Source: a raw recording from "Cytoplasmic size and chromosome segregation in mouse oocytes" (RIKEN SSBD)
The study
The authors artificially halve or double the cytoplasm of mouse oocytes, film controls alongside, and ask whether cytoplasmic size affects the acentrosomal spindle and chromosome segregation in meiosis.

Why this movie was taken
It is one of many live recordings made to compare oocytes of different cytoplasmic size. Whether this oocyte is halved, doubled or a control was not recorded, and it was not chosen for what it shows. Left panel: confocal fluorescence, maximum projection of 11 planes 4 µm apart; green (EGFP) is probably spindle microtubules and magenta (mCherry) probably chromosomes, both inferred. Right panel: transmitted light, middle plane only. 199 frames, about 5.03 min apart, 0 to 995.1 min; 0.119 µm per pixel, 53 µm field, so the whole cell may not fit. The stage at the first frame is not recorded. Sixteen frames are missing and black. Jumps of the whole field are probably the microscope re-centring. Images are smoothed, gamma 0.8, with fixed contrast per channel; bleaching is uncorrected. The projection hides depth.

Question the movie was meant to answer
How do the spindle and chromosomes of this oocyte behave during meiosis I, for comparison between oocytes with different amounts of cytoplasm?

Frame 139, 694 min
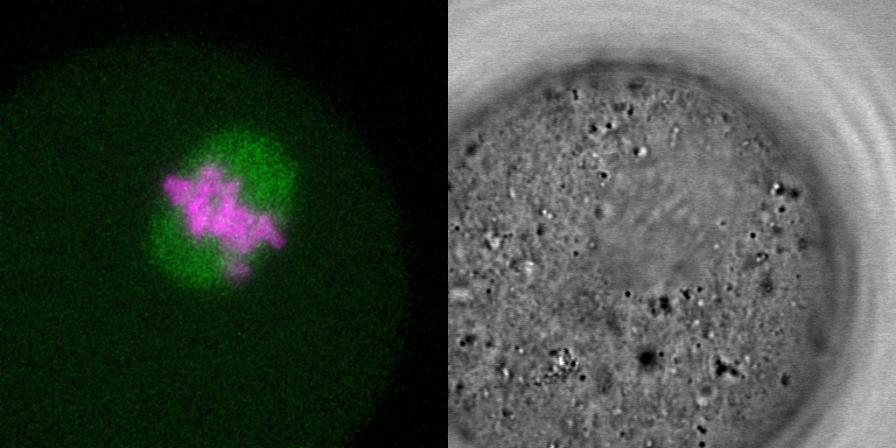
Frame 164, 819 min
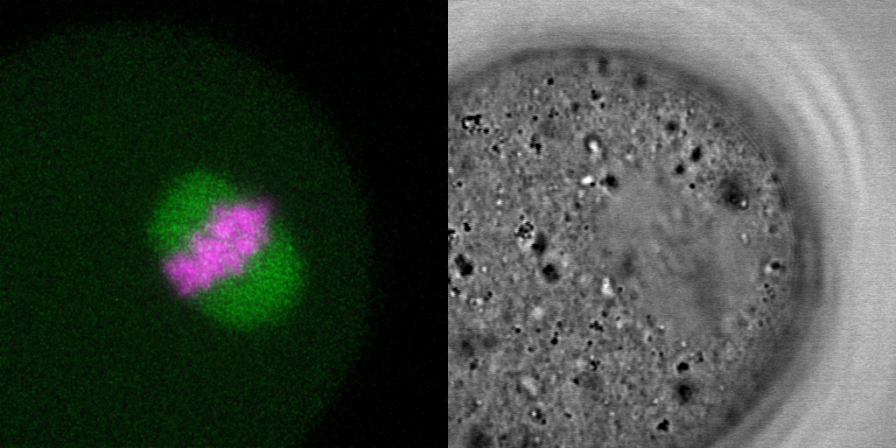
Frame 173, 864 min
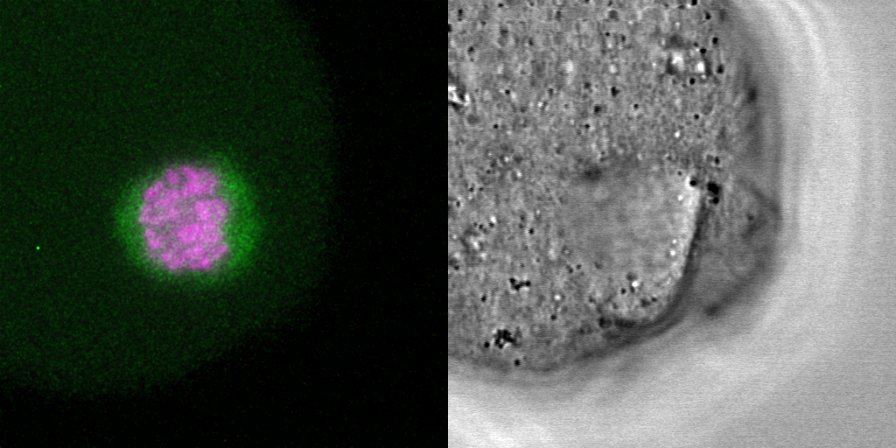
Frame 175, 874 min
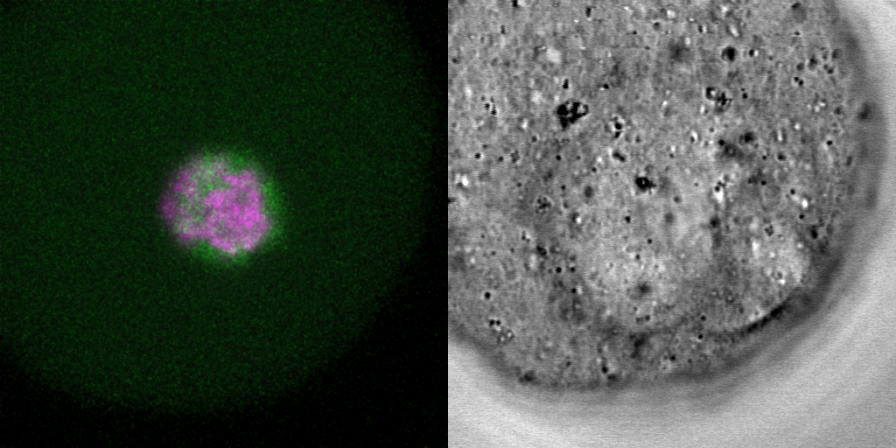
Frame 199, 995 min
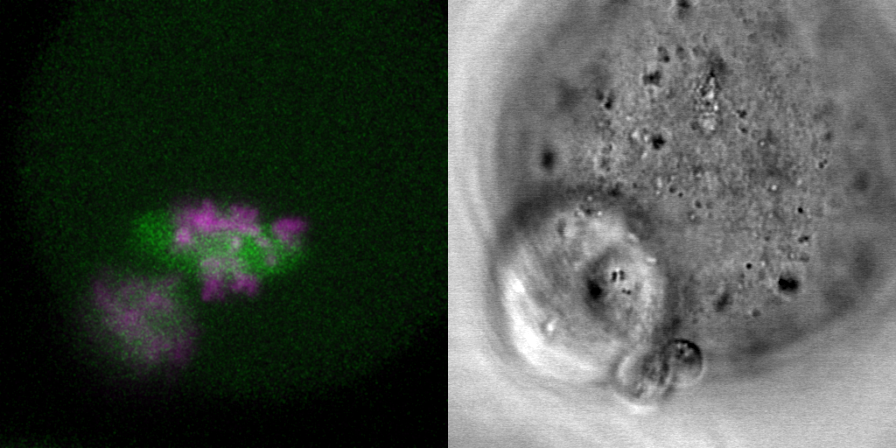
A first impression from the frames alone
Anaphase I spindle lies along the cortex and raises two lobes before one polar body forms. Frames: at 880 min the two sets lie side-on about 15 µm apart, with two rounded organelle-poor cortical domains in transmitted light matching their spacing. By 895-910 min the sets overlap in view and one dome remains. Established: MI spindles commonly present one pole to the cortex, whereas a parallel spindle that rotates is typical of MII. Inference: in a small cell, the spindle may reach the cortex side-on, so both chromosome sets induce protrusions and rotation then resolves the competition. Such geometry risks a large polar body or near-symmetric division.

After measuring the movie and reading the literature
Dividing egg briefly bulges twice, keeps one
In the first meiotic division of one small mouse egg cell, the division machinery lies along the cell surface, a bulge rises over each chromosome set for about 5-10 minutes, and the machinery then swings end-on so that one bulge is left; one fused, larger egg cell clearly does the same and a third is unclear.

Two limits come first. No z-stack or actin marker is available, so the exact starting angle and the cause of the lobes are untested. And of three anaphases in the movies opened, two follow the proposed sequence and one (L6) does not follow it cleanly.

When a mouse oocyte divides it throws half its chromosomes into a small polar body. In meiosis I the spindle usually arrives pole-first; in meiosis II it lies flat and rotates. The reader proposed that this small oocyte did the meiosis II manoeuvre in meiosis I.

The observation is real. At frames 176 and 177 the sets are 14.9 and 15.6 µm apart across the view. Frame 177 is decisive: two sharply focused lobes with a cleft, one set over each, while the main cell outline is blurred. By frame 179 there is one dome, the spindle is end-on and separation is 4 µm or less. The cell had rolled earlier, but at frames 177 and 179 the site sits within 4 µm of the centre of a 54 µm outline. Rolling therefore does not explain an apparent tilt of about 75° or more, if spindle length is kept. The projection hides depth, so an oblique start remains possible.

L29 is the clearest repeat, seen in profile: its spindle makes 11-15° with the local cortex at frames 98-100, with two lobes and a cleft, then 63° and 82° at frames 102 and 105. L6 goes partly against: in projection its axis runs from 89° at frame 101 to 1° at 108, the reverse order, and two lobes appear only late. Its spindle probably pointed along the line of sight, so I count it neither way. L4 has no visible anaphase.

Small size is not needed: L29 began with two nuclei, so it is a fused, large cell, whereas the main oocyte is about 57 µm across, fitting a halved one. Whether size alters frequency cannot be judged from one cell of each. The feared large polar body did not form; it is about 5% of oocyte volume. Both clear cells may have been manipulated, and the one with a zona is the equivocal one, so handling is a live rival.

Two lobes, furrow, rotation and collapse are well described in meiosis II (PMC8448345). The nearest meiosis I paper, PMC6168559, reports non-perpendicular anaphase spindles in untreated oocytes, asymmetry when one pole anchors, and cites rotation after anaphase. Only the two-lobe stage in meiosis I, in two cells, is left, and I found it only absent from the passages I read. The source abstract does not mention it; its full text could not be read. It is a new case of a known kind.

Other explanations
1. Whole-cell rolling mimics rotation. For: the main oocyte rolls between frames 173 and 176, and in-plane angle changes (155° to 81°) could be roll about the optical axis. Against: from 177 to 179 the site stays within 4 µm of the outline centre while projected separation collapses; L29's turn is measured against its own cortex. About 10% as the sole cause.
2. Projection: a maximum projection can make a tilted spindle look parallel, and shortening may be true shortening. A 15 µm projected length limits but does not fix the starting tilt; oblique entry is possible. Strict parallelism unproven; about 20% that the main case was clearly oblique. In L6 this problem is decisive.
3. Second lobe is out-of-focus cytoplasm, the reader's refutation. Against: at frame 177 both lobes have sharp edges in the same transmitted plane; L29 shows both in profile. About 5%.
4. One pole already perpendicular at 880 min. Against: the long axis lies across the view with the site face-on. About 5%.
5. General anaphase blebbing. Small blebs exist beside the lobes, but each lobe matches a chromosome set. About 10%.
6. Micromanipulation or zona removal favours this geometry. Not excluded: the main cell shows no visible zona, L29 was fused, and the only cell with a zona, L6, is the equivocal one.

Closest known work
PMC6168559 (Nat Commun 2018; opened, passages of Introduction, Results and Discussion): nearest, because it is mouse meiosis I. Same: untreated oocytes can enter anaphase I with cortical non-perpendicular spindles (midzone 7.1 µm from cortex) that furrow early at the near cortex; if one pole anchors, migration and protrusion give asymmetric division (n = 13, its Fig. 8f by legend), otherwise near-symmetric cleavage. It also cites earlier findings of a parallel metaphase I spindle rotating 90° after anaphase, akin to meiosis II. Differs: most of its spindles are perpendicular, and two lobes in meiosis I are not described in what I read. What is left as new is only that two-lobe stage in meiosis I, in two cells.
PMC8448345 (PLoS Biol 2021; opened, passages): same sequence of two protrusions over two DNA clusters, furrow between, rotation, collapse of one lobe. Differs: meiosis II, activated eggs; gives the mechanism (RhoA furrow against Cdc42 attraction).
PMC3179692 (opened, passages): parallel spindle, cap protrusion, unilateral furrow and rotation in second polar body extrusion; differs by stage.
PMC3690527 (opened, passages): N-WASP in two protrusions, then one, in anaphase II; a Cdc42 cap over segregating homologs in anaphase I.
PMC7341875 (search result only): long spindles furrow deep before protrusion in meiosis I.

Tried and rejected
My first draft counted L6 as a repeat; the local-tangent measurement gave the reverse order in projection (89° at frame 101 to 1° at 108), so I withdrew it. Global circle fits had suggested the same (3° to the radius at frame 101, 88° at 108), but with residuals up to 16 px. For the main movie the in-plane angle to the cell radius (79-87° at frames 176-177) has no meaning with the site face-on near the outline centre, so I used projected shortening. Per-set red sharpness and brightness do not give depth in a maximum projection: the sets differ (113 against 148 at frame 178), but I draw nothing from it. L29 circle fits failed, so its size rests on the two nuclei at frame 1. L4 could not serve as a negative control. In L29 the midpoint lay 14.5-18 µm from the outline, so its spindle was not pressed against the cortex.

